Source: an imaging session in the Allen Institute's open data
# A visual cortex neuron that hears every direction and answers mainly to two

The dendrites of one neuron in mouse visual cortex received enough information to tell which of eight ways a pattern was moving, on nine presentations out of ten. The cell body reported little of this. It responded mainly to two neighbouring directions, most strongly in the first half second, and within twenty minutes its calcium signal had lost three quarters of even that response. Its best-tuned synapses kept signalling about as strongly as ever.

After a brief opening volley, a moving pattern hardly raised the total glutamate signal on these dendrites. Some synapses became more active, others fell quiet, and the losses cancelled more than half of the gains. Seen from this one cell, a sustained stimulus mainly changed which synapses were active.

## The cell and the experiment

A pyramidal neuron in the upper layers of visual cortex collects thousands of excitatory synapses, most of them on dendritic spines. Each can release glutamate when an upstream neuron fires. The cell weighs this input against inhibition and occasionally fires itself. Many such cells prefer one orientation or direction of motion, and the question is how that preference arises from the inputs.

Here input and output were watched together in a four-month-old female mouse. A green sensor on the cell's surface, iGluSnFR4f, reported arriving glutamate. It decays in about 26 ms after a single presynaptic spike (Aggarwal and colleagues, 2025, Nature Methods). A red calcium sensor, jRGECO1a, reported activity in the cell body, or soma, as a stand-in for firing. The soma lay about 146 µm deep, probably in primary visual cortex. Its depth and spiny dendrites suggest a layer 2/3 pyramidal cell.

A fast two-photon microscope followed the soma and 156 glutamate sites on 16 short stretches of dendrite, in two planes about 20 µm apart. Each site is a putative synapse, and together they are a small sample of the cell's input. The stretches are assumed to belong to this neuron, although they were not traced back to it.

The mouse was head-fixed on a running disc and had no task. For 21 minutes it viewed full-field drifting stripes (gratings) in eight shuffled directions, 50 times each. Each grating lasted two seconds, passed two stripe cycles per second, and was followed by about a second of blank screen. No record of running, gaze or pupil size was available. Responses below are percentage changes in fluorescence. The glutamate signal reflects how much transmitter arrived, and says nothing about how strongly the cell responded to it.

## A selective soma sits among mixed inputs

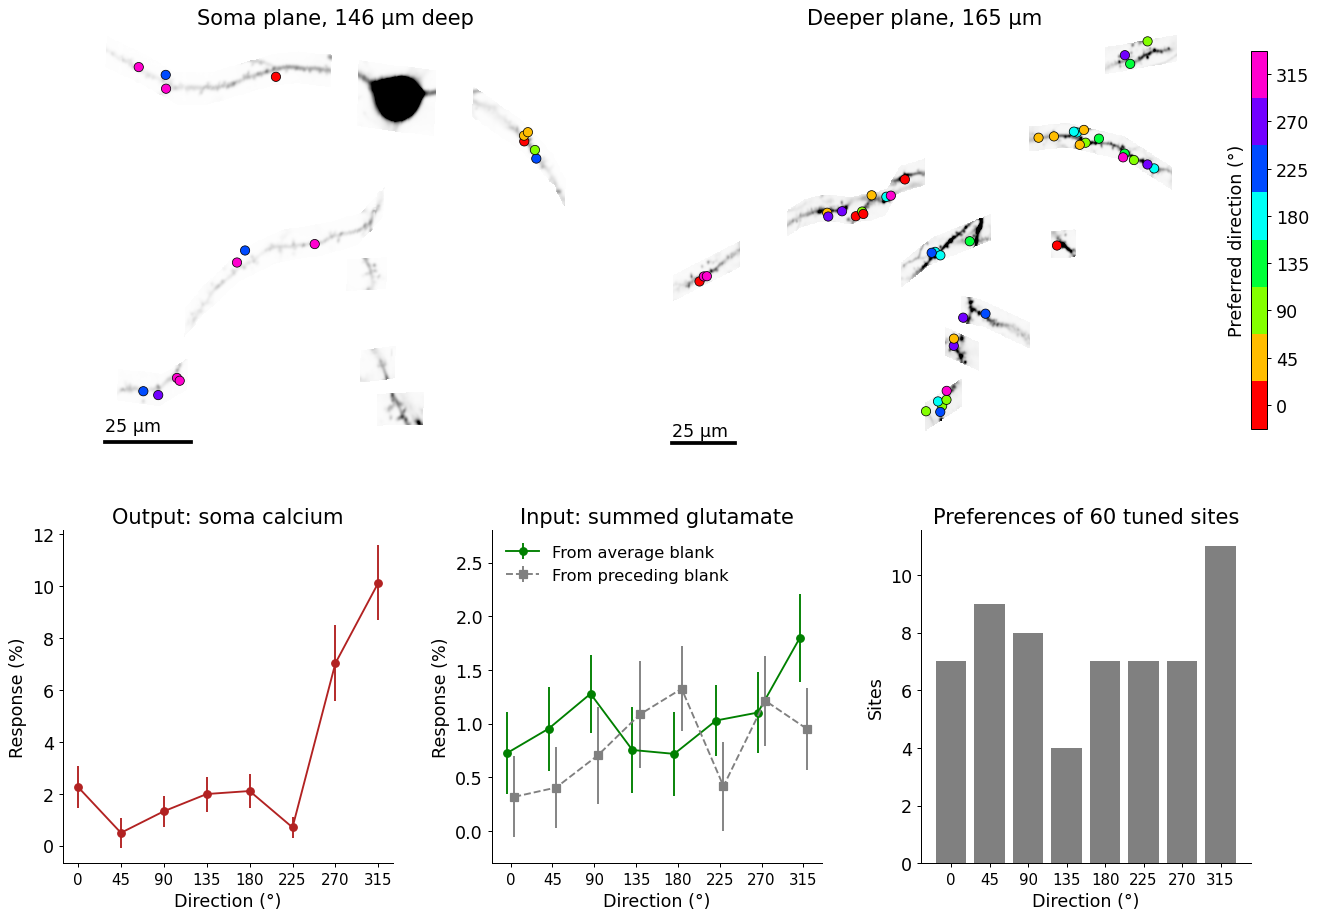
The soma preferred the direction labelled 315°. Its calcium rose by 10.2% on average during that grating, by 7.0% at the neighbouring 270°, and by about 2% or less at the other six directions, including the same stripes moving the opposite way. The cell produced about 0.6 detectable calcium events per second during its best grating and about 0.05 per second during the blanks.

Its synapses showed no such agreement. Sixty of the 156 sites (38%) distinguished directions more reliably than shuffled trials allow. Their preferences covered the whole circle, with four to eleven sites for each direction, which is indistinguishable from an even spread. Eighteen of the 60 favoured one of the soma's two directions, where chance would give 15.

Branches did not specialise either. Tuned sites 2 to 10 µm apart were no more alike than random pairs: their tuning curves correlated at −0.01, within a chance range of about ±0.10. Sites closer than 2 µm were alike (0.48), but at that distance two sites can share light or glutamate from a single synapse.

Even the summed glutamate signal showed no dependable preference over the two seconds. Measured from the average blank, it rose by 1.8% at 315° against 0.9% elsewhere, a hint of the soma's choice. But the total wandered between presentations, and happened to be high already before 315° gratings began. Measured from the blank just before each grating, the advantage was 0.2 percentage points (95% interval −0.6 to 0.9). Neither measure differed significantly across the eight directions.

Mixed preferences along the dendrites of a tuned cell are known from earlier work (Jia and colleagues, 2010, Nature). The probable mechanism is that the firing threshold magnifies a small advantage in excitation, perhaps too small to resolve in 156 sites. Synaptic strength and inhibition, both invisible here, may also contribute.

## Six synapses share an orientation but pulse out of step

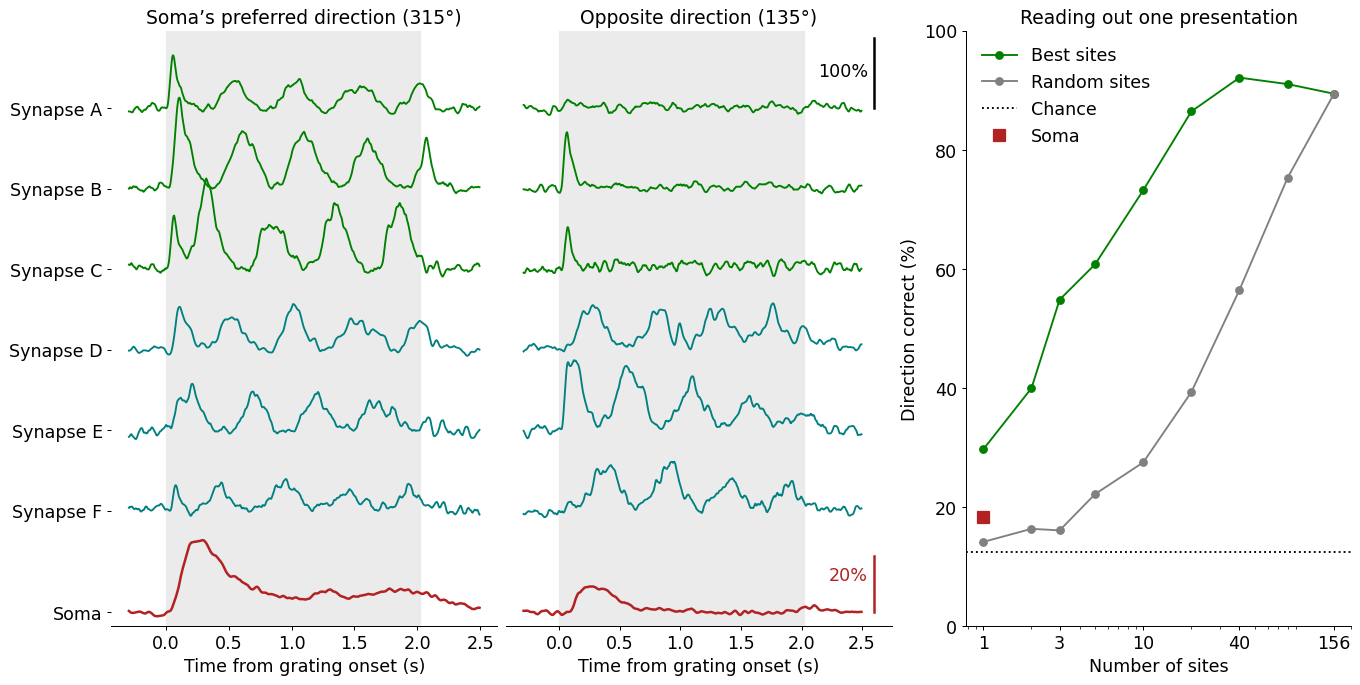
Six sharply tuned synapses, each on a different stretch of dendrite, responded to the stripe orientation that the soma liked. Three of them (A to C in the figure) shared its direction as well. They rose by 15 to 39% at 315° and by only 2 to 7% for the opposite motion. The other three (D to F) responded to both directions and actually preferred the opposite one.

So some direction selectivity arrives ready-made from upstream neurons. Whether the soma inherits its preference from these inputs is unknown, because other directions had equally strong backers. The three leading sites for 315° (D, B and A) gave it an edge of 0.9 percentage points in the summed signal. The leading three for 135° gave 1.0 and those for 90° gave 0.8, yet the soma responded only weakly to either. In other work, layer 2/3 cells largely kept their orientation preference even after whole dendrites were cut away (Park and colleagues, 2019, Nature Communications).

All six synapses pulsed twice a second, once for each passing stripe. This is the signature of upstream cells that care where the light and dark bars fall, as cortical simple cells do. Such locking was common, and was detectable at 46 of the 156 sites. But the six did not pulse together. Their peaks fell at about 25, 30, 110, 195, 350 and 440 ms within the 500 ms cycle, and kept nearly the same spacing in both halves of the session. B and C alternated almost exactly. Added together, the six retained a fifth to a half of the rhythm they would have produced in step, depending on how they are weighted. Random timing would typically leave about 40%.

The soma showed no clear stripe rhythm at 315° and only a weak one at 270°, although its slow sensor would blunt both. Pooling inputs of the same orientation but different timing is the classic recipe for a complex cell, which responds wherever the stripes fall. This neuron has the ingredients. Nothing shows that they were chosen for the purpose, since the timing of its rhythmic inputs was about as scattered as chance predicts at both directions.

The rhythms also drifted together. Late in the session, pulses came about 75 ms earlier at 315° and about 50 ms later for the opposite motion. The shifts across all eight directions suggest that the mouse's gaze had moved by about 3°.

## The dendrites carry far more than the soma passes on

A simple linear readout of the glutamate sites, tested on presentations it had not been trained on, named the direction correctly 90% of the time. Chance is 12.5%. The best single site gave 30%, the best three 55%, the best ten 73% and the best forty 92%. It took about forty randomly chosen sites to equal the best three.

The information arrived quickly and left with the stimulus. The first 100 ms of a grating already supported 42% correct, and the first half second 68%. Between 0.2 and 0.7 s after the grating ended, accuracy was below 20%.

The soma's own signal gave 18%, about the same as a typical tuned site, and the plain sum of all sites gave 14%. One number per presentation cannot be expected to separate eight directions well, and the readout has the advantage of knowing which synapse is which. The information lies in the variety of the inputs, which together deliver a nearly complete account of direction to these dendrites. One could guess that this gives the neuron the raw material to adopt another preference by changing synaptic strengths alone.

## After an opening volley, suppressed synapses cancel much of the drive

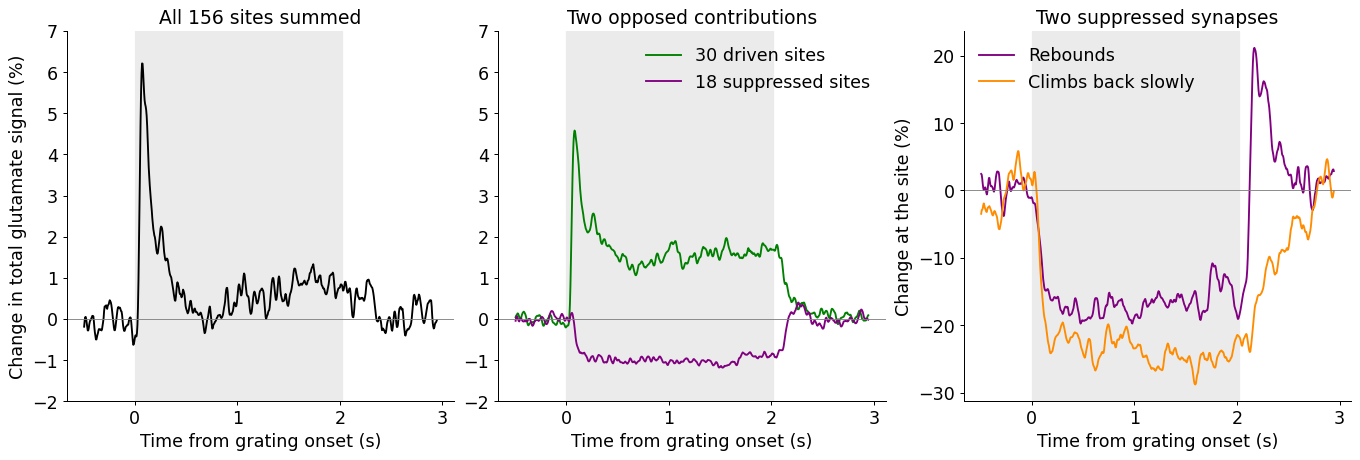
Gratings of every direction began with a volley of glutamate. The summed signal started to rise about 40 ms after onset, peaked just above 6% at 70 ms, and had halved by 150 ms. From half a second onward it averaged only 0.6%, about a tenth of the peak.

The soma followed this time course. On 64% of presentations of its best direction it produced a calcium event within the first half second, at a median delay of 110 ms. Across its two favoured directions, events came at about 1.1 per second in that window and at 0.2 to 0.4 per second afterwards. The size of the volley does not explain the cell's choice, however. Gratings at 0° evoked nearly as much early glutamate as those at 315° (5.0% against 5.7%), yet triggered an early event on only 11% of presentations. Which synapses are active, or how much inhibition comes with them, probably also matters.

The collapse of the total did not reflect exhaustion of the tuned inputs. The 28 strongest tuned sites still gave 79% of their first-cycle response on the fourth stripe cycle. Instead, two other things happened. An onset response involving a third of the sites ended, and other synapses stayed below their blank-screen level.

Averaged over directions, gratings drove 30 sites and suppressed 18, the latter mostly regardless of direction. The typical suppressed site dimmed by 4% and the strongest by 23%. In the sustained part of the response, the driven sites added 1.6% to the total signal and the suppressed sites took away 1.0%, over half of it at just three sites. When the groups were chosen on half the trials and measured on the rest, suppression still cancelled 55 to 65% of the drive.

The end of a grating was a signal too. Six sites gave a distinct burst that peaked 90 to 225 ms after the stripes vanished. One strongly suppressed synapse overshot its blank level by about 20%, while another climbed back slowly over most of a second. The soma gave no evident response to the ending.

Cells that are suppressed by high-contrast patterns are known in mouse visual cortex, where inhibitory VIP interneurons are a major example (Millman and colleagues, 2020, eLife). The signals here are glutamate, so they point to excitatory cells with similar behaviour. Those cells may be silenced by the broad inhibition that a full-field grating recruits. Whether they lie in cortex or thalamus is unknown.

Two observations call for caution. Seventeen of the suppressed sites lay in the deeper plane, where unusable frames were more common during blanks than during gratings, which raises the possibility of movement. Yet all 18 stayed suppressed in presentations with no lost frames, and seven lay within about 3 µm of a driven site. Also, only the two strongest were clearly suppressed relative to the long blank that opened the session. At the weaker sites, the apparent suppression may partly be a lingering response to the end of the previous grating.

## The soma responds when many synapses swell together

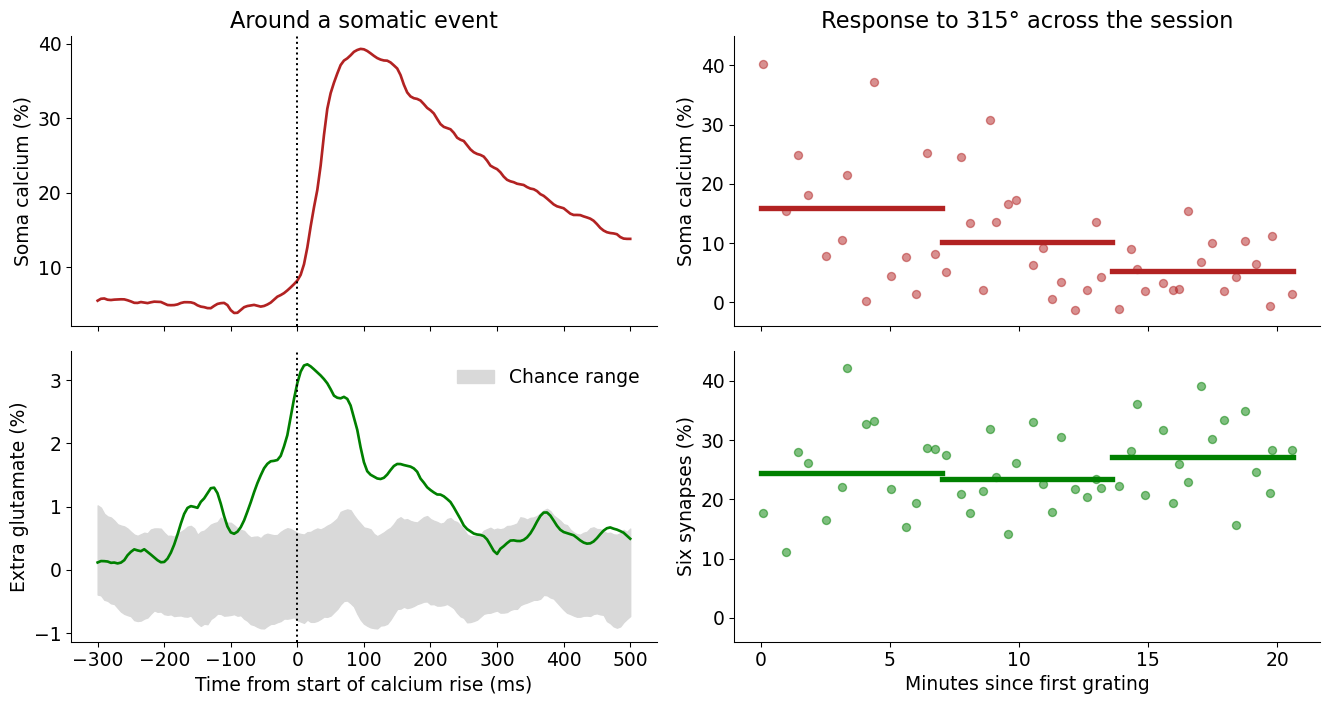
The same grating sometimes evoked a large somatic event and sometimes nothing. The dendrites showed part of the reason. Across more than 160 events, summed glutamate in the 100 ms before calcium began to rise averaged 1.4% above its usual level for that direction and moment (chance range ±0.6%). The excess built up over roughly 150 ms and peaked near 3% as calcium began to rise. It also preceded events that occurred well away from grating onset.

This swell was spread widely. Three quarters of the sites leaned upward, in both planes. Even sites with no detectable visual response took part, at about half the strength of the tuned ones. Because the swell came before the calcium and faded faster, it cannot simply be red calcium light leaking into the green measurement.

Whole presentations told the same story. With direction and slow drift accounted for, average glutamate and somatic response correlated at 0.33, against a chance range of ±0.13. Allowing for lost frames and for changes in the soma's green brightness left 0.29. The six sharply tuned synapses alone gave 0.24, within the range for six sites picked at random.

Part of this shared fluctuation was slow. Glutamate during the previous grating, three seconds earlier, still predicted the soma's response with a correlation of 0.22, or a marginal 0.14 when only discrete events count. A plausible reading is that tuned synapses set which stimulus can make the cell fire, while the state of the surrounding network helps decide whether it does. Arousal or running could drive that state, and neither could be checked. A published model gives a related account, in which synchronous strong inputs act against a background of many weak ones (Buchholz and colleagues, 2023, PLoS Computational Biology).

## The output fades while the tuned input holds

Between the first and last seven minutes, the soma's response to its two favoured directions fell from 16.3% to 3.9%. That is 24% of its starting size, with a 95% interval of 15 to 37%. At 315° it fell to about a third, and at 270° to about a seventh. Events during these gratings became rarer, from 0.76 to 0.30 per second. Events in general became smaller, from a median of 36% to 27%.

The tuned synapses did not follow. Relative to their baseline brightness, which dimmed by about a sixth, the six that matched the soma's orientation averaged 25% at 315° early in the session and 27% late. The 28 strongest tuned sites gave 23.5% and 23.3% at their own best directions. Direction could be read from the dendrites with 94% accuracy early and 95% late, with a dip to 85% between.

Other parts of the input did change. The opening volley lost 30% of its size (95% interval 10 to 47%). Suppression halved, from 1.4% to 0.7% of the total signal, as the most suppressed synapses grew quieter during the blanks. These changes and the apparent shift of gaze hint that the mouse's state was changing, although the soma's response did not track that shift from trial to trial.

A cell that fires mainly on the volley, and only just reaches threshold, could turn a 30% loss of input into a much larger loss of output. Growing inhibition or falling arousal would do the same. Population responses in mouse visual cortex are known to decline over minutes of repeated gratings (Chaloner and Cooke, 2022, Frontiers in Cellular Neuroscience). This session suggests that a cell can fade in this way with little change at its most selective synapses.

The measurement itself remains a rival explanation. The soma's resting red fluorescence fell by only 16% and its noise did not change, so simple dimming is not enough. But laser damage to the cell or its calcium sensor could make events both smaller and rarer. Without an electrical recording, the size of the true fall in firing is uncertain.

## Two sites where the signal lingers

At eight active comparison sites, large glutamate transients fell to about a third of their peak in 25 to 55 ms, near the speed of the sensor. Two sites, 4 µm apart on one stretch of dendrite, took 155 and 180 ms. With one neighbour that shares their signal, they were the slowest of all 156. Their events were also unusually large, and at matched size lasted about twice as long as those at other very active sites.

The two were independent of each other (correlation −0.02) and of the soma (0.03 or less). That argues against movement of the branch, or a spike spreading into it from the cell body. Glutamate may be cleared slowly at these spots, perhaps because few glial transporters lie nearby, or release may continue in a tapering burst. A local peculiarity of the sensor is equally possible. These are guesses.

## What this cell suggests

In this one neuron, in one mouse, the sampled input had three distinguishable parts. Tuned synapses carried a stable account of direction. A brief, broadly tuned volley marked the start of each stimulus. A diffuse fluctuation, shared across branches, varied from moment to moment. The soma's timing followed the second and its variability tracked the third, but its preference could not be reliably predicted from the first. These are correlations, and they leave out inhibition and synaptic strength. They suggest that a cortical cell's unreliable, fading response can coexist with a precise and steady description of the stimulus on its own dendrites.

